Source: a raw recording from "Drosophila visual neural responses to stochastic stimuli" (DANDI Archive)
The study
The authors image neurons of the motion-detection circuit in the optic lobe of living fruit flies viewing visual stimuli. They alter ion channel expression in single cell types to ask how the timing of excitatory and inhibitory inputs to the direction-selective T4 and T5 cells relates to speed tuning.

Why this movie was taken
It is one of many recordings, which include control flies, and was not chosen for what it shows. This female fly carries RNAi against the calcium channel cacophony in CT1, an inhibitory amacrine cell. CT1 expresses GCaMP6f (single grey panel, brighter when calcium rises); the file's location label says lobula. The session used visual stimuli, but what was shown during this clip, and when, is not stored. The clip is an excerpt (raw frames 1087-1866 of 11577) lasting 59.69 s: 195 frames, each averaging 4 raw frames, about 0.31 s apart. Times assume 13 Hz; the series header says 3 Hz, taken to be an error. Averaging hides faster changes. Stored frames appear already motion-corrected; 16 raw frames were moved back, so black margins and jumps can occur. Smoothing is 1 px, contrast fixed, enlargement 2x, bleaching uncorrected. Stripes or uniform flicker are probably stray stimulus light. Scale is not recorded; the picture may be rotated or mirrored.

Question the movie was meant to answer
Does the calcium signal of CT1 change over time in a fly with cacophony RNAi during a visual-stimulus session, and if so, where and how?

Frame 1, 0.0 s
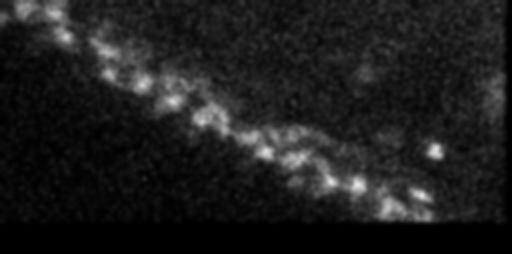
CT1 is a wide-field inhibitory neuron, and the strip of beads crossing this tissue is most likely its column-by-column terminals in the first lobula layer, where the OFF-motion T5 cells have their dendrites. From other work, each optic lobe holds one CT1 cell, which places a GABA-releasing bouton in nearly every column of the lobula and of medulla layer 10, joined by neurites so thin that each bouton acts almost as its own local unit. In the lobula the boutons are driven largely by Tm9, which reports light decrements, and they supply T5 with inhibition offset in space from its excitation.

Calcium enters such terminals through voltage-gated channels, including cacophony, the Cav2-type channel that also triggers transmitter release. Here RNAi targets cacophony in CT1, so the question is how the boutons' calcium still varies during the session; how much channel remains is unknown.

At this moment GCaMP6f is readable in many boutons at once, with unequal brightness and a fainter fringe beside the main row that may be linking neurites or out-of-plane terminals. One frame cannot separate resting calcium from a response, since indicator amount and focus also set brightness. The isolated bright spot off the row could be a CT1 neurite or another labelled structure.

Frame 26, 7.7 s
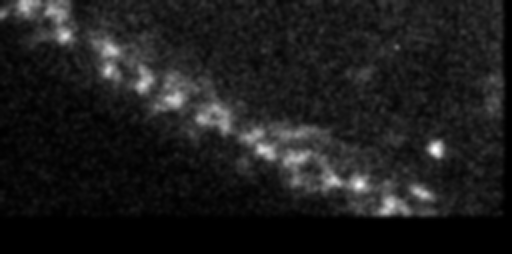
CT1's lobula boutons hold a roughly steady calcium level through these 7.7 s. The same terminals stay lit along the row, and no group of neighbouring columns brightens and then decays, nor does a wave travel from bouton to bouton. The row blurs and sharpens as a whole, and the isolated spot changes shape along with it, which fits small brain movements better than calcium entry. The fading of the last terminals is also suspect, because they lie at the edge of the shifted image.

Steady fluorescence is probably resting calcium, perhaps supported by tonic input from Tm9, which in other work signals light level in a sustained way. Reduced cacophony could flatten the boutons' responses, but so could a blank screen or a stimulus outside these columns' receptive fields, so this calm says nothing yet about the knockdown. Brief, small transients in single boutons could be lost in the averaging and noise.

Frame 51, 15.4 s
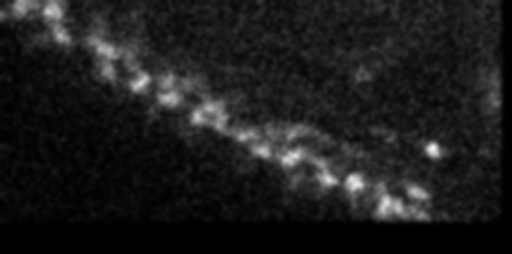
CT1's lobula boutons still hold their calcium near the same level, so a second stretch of almost eight seconds passes without a clear response. The same terminals stay lit in the same order, and their small brightenings and dimmings reverse from one moment to the next without the quick rise and slower decay expected of a GCaMP6f transient. The terminals at the end of the row are again visible as the tissue shifts back into view, which supports reading their earlier fading as movement.

The fainter fringe beside the row briefly looks like smooth arcs around 14 s, then beaded again. This fits thin CT1 neurites passing through focus, though motion within an averaged frame could also smear boutons into lines.

The boutons are probably near resting calcium, with entry and removal balanced. Whether lower cacophony contributes cannot be told without stimulus times or a control fly.

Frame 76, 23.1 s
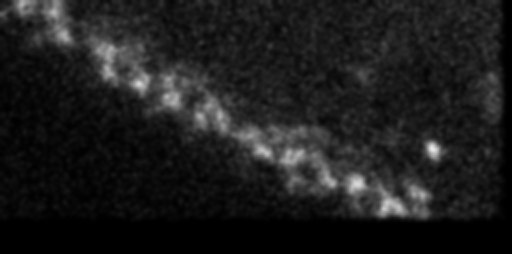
CT1's boutons show no clear calcium response in this interval either, and the row ends with the same terminals lit at much the same level. The nearest thing to a local event is the brightest bouton near the isolated spot, which is about a quarter brighter in the single frame at 22.8 s and back to its usual level by 23.1 s; a smaller flicker in the same bouton at 16.6 s stays within its ordinary variation. A brief calcium entry confined to one column is possible, since CT1's terminals can act separately, but a rise lasting one frame soon after a movement fits a small focus shift equally well.

Around 21.8 s every bouton and the isolated spot smear in the same direction, then largely sharpen by 23.1 s. Calcium entry would not stretch all the structures together, so the brain probably moved, perhaps as the fly contracted muscles in its head. The boutons' return to similar brightness suggests their resting calcium was not lastingly altered.

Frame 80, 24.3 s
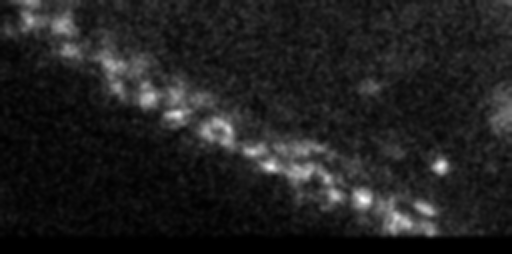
CT1's lobula terminals keep their calcium near the earlier level while the brain moves again. The whole row and the isolated spot hold nearly still until 23.7 s, smear together at 24.0 s, and by 24.3 s are sharp again but displaced in the same direction. Calcium entering boutons would brighten them in place, so this is movement, or the alignment's correction of it. The terminals' brightness after the shift is close to what it was before, and the crisper beads probably reflect less blur rather than more calcium.

With the tissue steadier, one terminal midway along the row resolves into a ring around a dark centre, more clearly than at 23.4 s but at the same place as fainter rings at 4.9 and 16.3 s. CT1 membrane may be wrapping unlabelled processes there, perhaps T5 dendrites or Tm axons, although several small varicosities seen in one plane would look similar. The diffuse patch apart from the row also looks somewhat brighter, but it lies at the image edge and may simply have come closer to focus.

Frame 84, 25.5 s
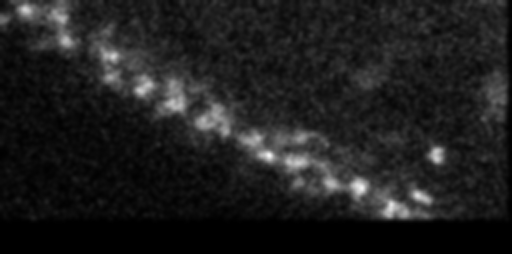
CT1's lobula boutons again show no calcium response. The tissue stays displaced until 24.9 s and then slides most of the way back by 25.2 to 25.5 s, carrying the row and the isolated spot together. Around 25.2 s the terminals toward the far end of the row, away from the isolated spot, blur more than those near it, then resolve into beads by 25.5 s. Uneven movement or tilt of the brain through the focal plane explains this better than calcium entry, which would make boutons brighter rather than less distinct. The brightest bouton near the other end keeps roughly its level throughout, and the faint fringe beside the row is as dim as at the start even while the tissue is displaced.

The ring midway along the row fills in by 25.2 s and becomes a cluster of beads at 25.5 s, while a similar dark centre appears briefly in a neighbouring cluster at 24.6 s. These openings therefore depend on the plane sampled. Several varicosities packed around an unlabelled gap now seem at least as likely as membrane wrapping a process. The diffuse patch is dim again, which favours focus over a calcium rise there.

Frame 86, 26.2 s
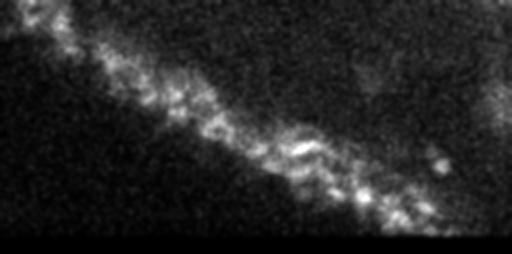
CT1's lobula layer begins its largest change so far, and a calcium rise along the fringe beside the boutons is a serious possibility. At 25.8 s the faint arc there nearly doubles in fluorescence within one 0.3 s frame, and by 26.2 s it stands at about two and a half times its starting level. The boutons themselves have gained less than a tenth. The row looks wider because the fringe and the gaps next to it fill in.

The tissue is moving out again at the same moment, and the isolated spot dims and changes shape instead of brightening, so a change of depth is probably part of this. It is unlikely to be all of it: at 24.3 to 24.9 s the tissue lay at almost the same displaced position while the arc was still dim. A depth change with no sideways trace would still be needed to explain the arc without calcium.

Loops around dark centres now appear at several places along the row. CT1 processes may be surrounding unlabelled neurites there, though packed varicosities could still look this way.

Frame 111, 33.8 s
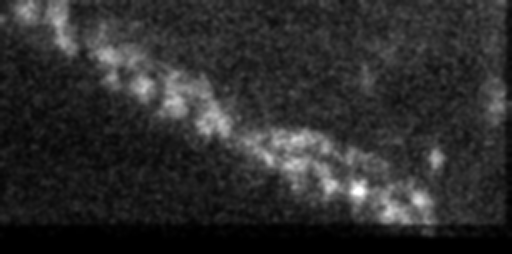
CT1's arbor now gives the best candidate for a real calcium rise. The arc-shaped process beside the row keeps climbing, reaches about three and a half times its starting fluorescence by 28.6 to 30.2 s, then slowly declines until 32.6 s. The fringe nearer the midway ring brightens in step, and from 26.5 s the boutons run mostly 10 to 30% above their opening level. All this happens nearly in place: the arc stays bright whichever way the tissue shifts, while the isolated spot, dimmer at first, has regained its earlier level by 27.1 s. Depth remains a possible contributor, but calcium now explains the set of changes better.

Two brief events sit on top. At 27.4 s the boutons lose nearly half their fluorescence for one frame while the spot and the terminal near it do not, probably a flick in depth. Around 32.9 s everything smears; afterwards the arc is at only about twice its starting level and the boutons are near theirs.

Stray light rises abruptly at 28.3 s and stays up, so a stimulus display probably came on. The arc's rise began more than 2 s earlier, so that step did not start it.

If real, several seconds of elevation imply continued entry, probably through residual cacophony or other channels. CT1's linking neurites are only about 0.1 µm thick [PMC6338461], so a process this bright may be a thicker branch, or another labelled cell.

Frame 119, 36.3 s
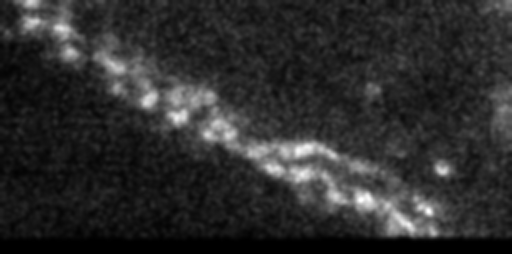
CT1's arbor remains in a milder version of the elevated state rather than returning to its start. The arc-shaped process, indistinct at 33.8 s, is a continuous curve again by 34.8 s and still shines at nearly twice its opening level; by 36.3 s it has grown to well over twice. The boutons sit near or slightly below their opening level until about 35 s and then reach nearly a fifth above it at 36.0 to 36.3 s, so a small second calcium rise is plausible.

Focus complicates this. The isolated spot tightens from a smear into a compact dot, and at 35.1 s the row, arc and spot dim and blur together before recovering by 35.4 s. A shared loss and return this fast, with blur, fits brain movement spreading the light better than calcium leaving and re-entering every compartment. Better focus alone, however, would not keep the arc twice as bright as at the same positions before 25.5 s.

The arc joins the row at one end, probably as a neurite or a tilted part of the terminal layer.

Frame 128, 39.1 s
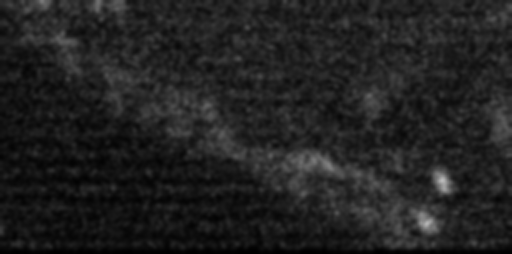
CT1's lobula arbor stays mildly elevated until 37.8 s, with the arc a little brighter than at 36.3 s, then loses most of its fluorescence, either because it left focus or because its calcium fell. At 38.2 and 38.5 s the row and arc smear, but the light is spread rather than lost. The real loss follows: the boutons are at roughly 60% of their opening level at 38.8 s, still recognizable, and near 15% at 39.1 s as the tissue shifts farther than at any earlier time. The isolated spot and one terminal near it stay bright, so a general loss of light is not enough. They may extend deeper through the tissue and so survive a change in depth.

Movement is probably the main cause, given how far the tissue has shifted and the loss of detail. However, at 38.8 s the terminals keep their pattern while dimmed, as a shared fall in calcium would leave them. In other work CT1's lobula terminals lose calcium when light increases where they prefer decrements [PMC8371135]. The stray light, up since 28.3 s, does not change as the terminals dim, so it gives no cue for such a response. Terminals that return to focus still dim would favour calcium; a quick, bright return would favour movement.

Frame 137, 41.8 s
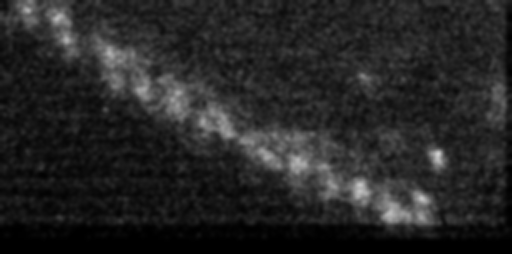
CT1's lobula boutons recover toward their earlier level, but the arc beside them does not regain its brightness, so the elevated state that began near 26 s has ended. The boutons are near 15% of their opening level at 39.4 s, about three quarters at 40.0 to 40.3 s, a fifth at 40.9 s, and 80 to 90% at 41.5 to 41.8 s. The arc, about twice its starting level before the fade, comes back at 41.5 and 41.8 s near where it started. A shared loss of focus would restore both alike, so calcium in that process, and perhaps in the boutons, probably fell during these seconds; a lasting change of depth is the alternative.

The two deep dips themselves are probably mostly loss of focus. They occur while the tissue is most displaced, and the spot and the terminal near it stay bright, fitting structures that extend through more depth. The match is imperfect: between 40.6 and 40.9 s the boutons halve with little sideways shift, and at 40.9 s the arc and row keep their outline while dim. A shared calcium drop superimposed on the movement remains possible.

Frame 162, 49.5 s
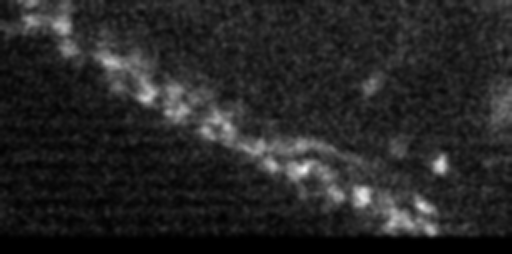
CT1's lobula terminals settle close to their earlier resting level, about a tenth lower, and show no rise and decay that clearly stands apart from focus. The row is crisp at 42.8 s, hazy at 44.3 s, crisp at 44.6 and 45.5 s, and smears again at 48.0 and 48.6 s, yet the light summed over the whole strip changes little. Detail comes and goes while the total holds, as movement would do. The absence of any lasting deficit argues against a sustained calcium drop around 39 s, and slow bleaching could explain the small difference from the start.

The arc stays at its opening level throughout, with no return of the brightening seen from 26 to 38 s. The brightest bouton near the spot is strongest around 42.8 and 45.2 s, both in well-focused frames, so separate calcium entry there is possible but not needed.

A ring around a dark centre recurs midway along the row at 48.3 s, so this is probably stable anatomy. By 49.5 s the arc extends farther as a smooth, thinning line beside the boutons, which favours a neurite over a tilted terminal layer.

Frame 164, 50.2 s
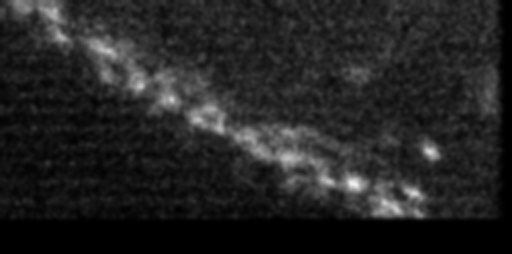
CT1's lobula terminals keep their calcium near the earlier level while the brain makes another brief movement. The boutons and the isolated spot blur and dim together at 49.8 s, then are sharp again by 50.2 s, with the whole arbor displaced in one direction. The brightest bouton near the spot returns to about its previous level, so there is no sign of lasting calcium entry or loss.

The recovery is uneven. The arc beside the row stays fainter and more broken, and its thin far end is barely traceable, while the nearby boutons are crisp. A small change in depth or tilt would do this if the neurite lies in a slightly different plane from the terminals; a calcium fall limited to the neurite is possible but less likely, as its loss began with the movement.

The ring midway along the row is now clearer than at 49.5 s, again at the same place along the arbor. This supports stable anatomy, probably CT1 processes around an unlabelled gap.

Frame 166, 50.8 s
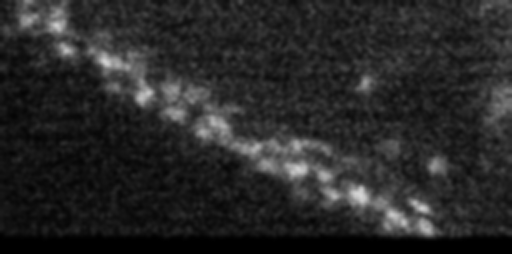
CT1's lobula terminals show no separate calcium response here; the arbor is probably being sampled at a slightly different depth as the brain slides back. Boutons in the row soften and merge at 50.5 s, then separate into compact beads by 50.8 s, and the brightest one stays near its earlier level, broader rather than clearly brighter.

Other structures change in opposite directions. The isolated spot dims and loses its sharp core, while a second small spot deeper in the tissue, barely visible at 50.2 s, becomes compact, and the arc beside the row regains definition. Neither a shared calcium change nor a change in light would do this, whereas tilt or depth would. The arc's return supports a focus loss, not a calcium fall, at 50.2 s.

The arc now looks beaded, so it may be a CT1 neurite carrying small varicosities. The midway ring has partly filled in, showing that even stable anatomy there appears open only in some planes.

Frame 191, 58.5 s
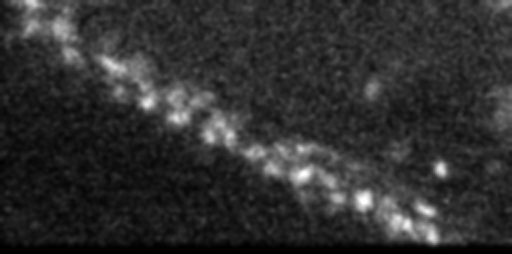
CT1's lobula terminals are disturbed by a series of brief brain movements and return each time to about their earlier calcium level. At 52.0 s the boutons merge into a broad, grainy band and the isolated spot breaks into a smear, but beads are back by 52.3 s. The row is crisp at 56.0 s, smears at 56.9 and 57.8 s, and is crisp again at 58.5 s. The light summed over the strip barely changes through most of this, and the same bouton pattern returns, which fits motion and depth change rather than a shared calcium transient.

The brightest bouton near the spot, and another at the foot of the arc, are brighter at 57.2 to 57.5 s and again at 58.5 s than at 50.8 s, with smeared frames between. The same bouton is nearly as bright at 51.1 and 53.5 s and equally so at 56.0 s, and the spot is compact whenever this happens, so better focus probably accounts for much of it. The arc comes and goes slightly with focus and stays near its opening level.

Stray light has been up since 28.3 s and persists here, apart from brief drops at 56.3 and 57.8 s that coincide with blurred frames; no clear bouton response accompanies it. Weak responses could be hidden by the motion, so this does not show that cacophony knockdown silenced CT1.

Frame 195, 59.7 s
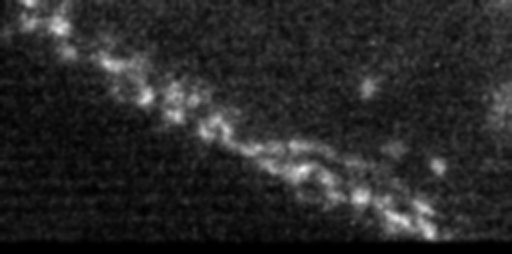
CT1's lobula terminals end the clip near their earlier resting calcium, after one more brief movement. The row, arc and isolated spot shift and blur together at 59.4 s, and by 59.7 s the same bouton pattern is back. The brightest bouton near the spot and the spot itself return dimmer than at 58.5 s, while the arc becomes a thin, continuous line reaching farther along the row. These opposite changes fit a different depth and weaken the case for slow calcium entry into that bouton at 57 to 58.5 s. A loop beside the foot of the arc has also opened, probably CT1 processes around an unlabelled gap.

The stray light present since 28.3 s continues, yet no distinct bouton response accompanies it in these last frames.

Over the minute, the rise from about 26 to 38 s, strongest in the arc around 28.6 to 30.2 s, remains the best calcium candidate, with focus as the main doubt. Without stimulus times or a control in this clip, it cannot show what cacophony RNAi did.

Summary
CT1 is a wide-field inhibitory neuron. In other work, its bouton in each lobula column is driven largely by Tm9, acts almost independently, and inhibits the OFF-motion cell T5. Calcium entering through voltage-gated channels, including cacophony, supports GABA release.

Here the row of terminals keeps a similar GCaMP6f pattern from 0 to about 25.5 s, probably near resting calcium. From about 22 s, repeated brain movements shift, blur or tilt the arbor. From 25.8 s the faint arc-shaped process and fringe beside the row brighten, the arc reaching about three and a half times its starting level by 28.6 to 30.2 s, while boutons along the row run mostly 10 to 30% higher and the isolated spot does not exceed its earlier level. The elevation declines, steps down around 33 s, recovers partly to 37.8 s, and has ended once the arbor is clearly in view again at about 41.5 s. In between, at 39.1 to 40.9 s, the terminals nearly vanish twice, mostly when the tissue is most displaced, so focus loss is the likelier cause. From 42 s to the end the same pattern keeps returning, close to its opening level, between brief movements.

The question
The movie answers this partly. CT1's calcium probably does change: the rise from about 26 to 38 s, strongest in the arc and fringe and weaker in the boutons, occurs nearly in place, and the arc is raised at every tissue position visited, unlike before or after. A lasting change of depth could still mimic it. It starts more than 2 s before stray light steps up at 28.3 s and stays up, so that step, probably the display, did not start it. The dips at 39 to 41 s cannot be assigned to calcium. No convincing column-by-column wave or isolated bouton transient appears, although averaging could hide small ones. In another clip a control fly's boutons also brightened together for several seconds, while a second control showed little beyond movement. Without stimulus times, neither the calm nor the rise can be attributed to cacophony RNAi.

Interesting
First, the arc changes far more than the boutons it joins. CT1's linking neurites are only about 0.1 µm thick [PMC6338461], so it may be a thicker branch of CT1, or a process of another labelled cell with its own calcium. I am fairly confident that it is a process, unsure whose. A volume stack with a membrane marker, compared with the connectome, would test this.

Second, a ring around a dark centre recurs midway along the row, already at 4.9 s and clearest at 24.3 s, and a loop opens near the arc's foot at 59.7 s. CT1 may wrap T5 dendrites or Tm axons there. The ring's recurrence is fairly secure, the wrapping a guess. Co-labelling T5 and Tm9, with expansion or electron microscopy, would decide.

Third, movements come in bouts after a calmer start, and the rise begins among them, before the stray light. A change in behavioural state, which in other work alters visual neurons, could link the two. The timing is clear, the cause uncertain. Filming the fly while imaging a calcium-insensitive second marker in CT1 would separate motion from calcium.

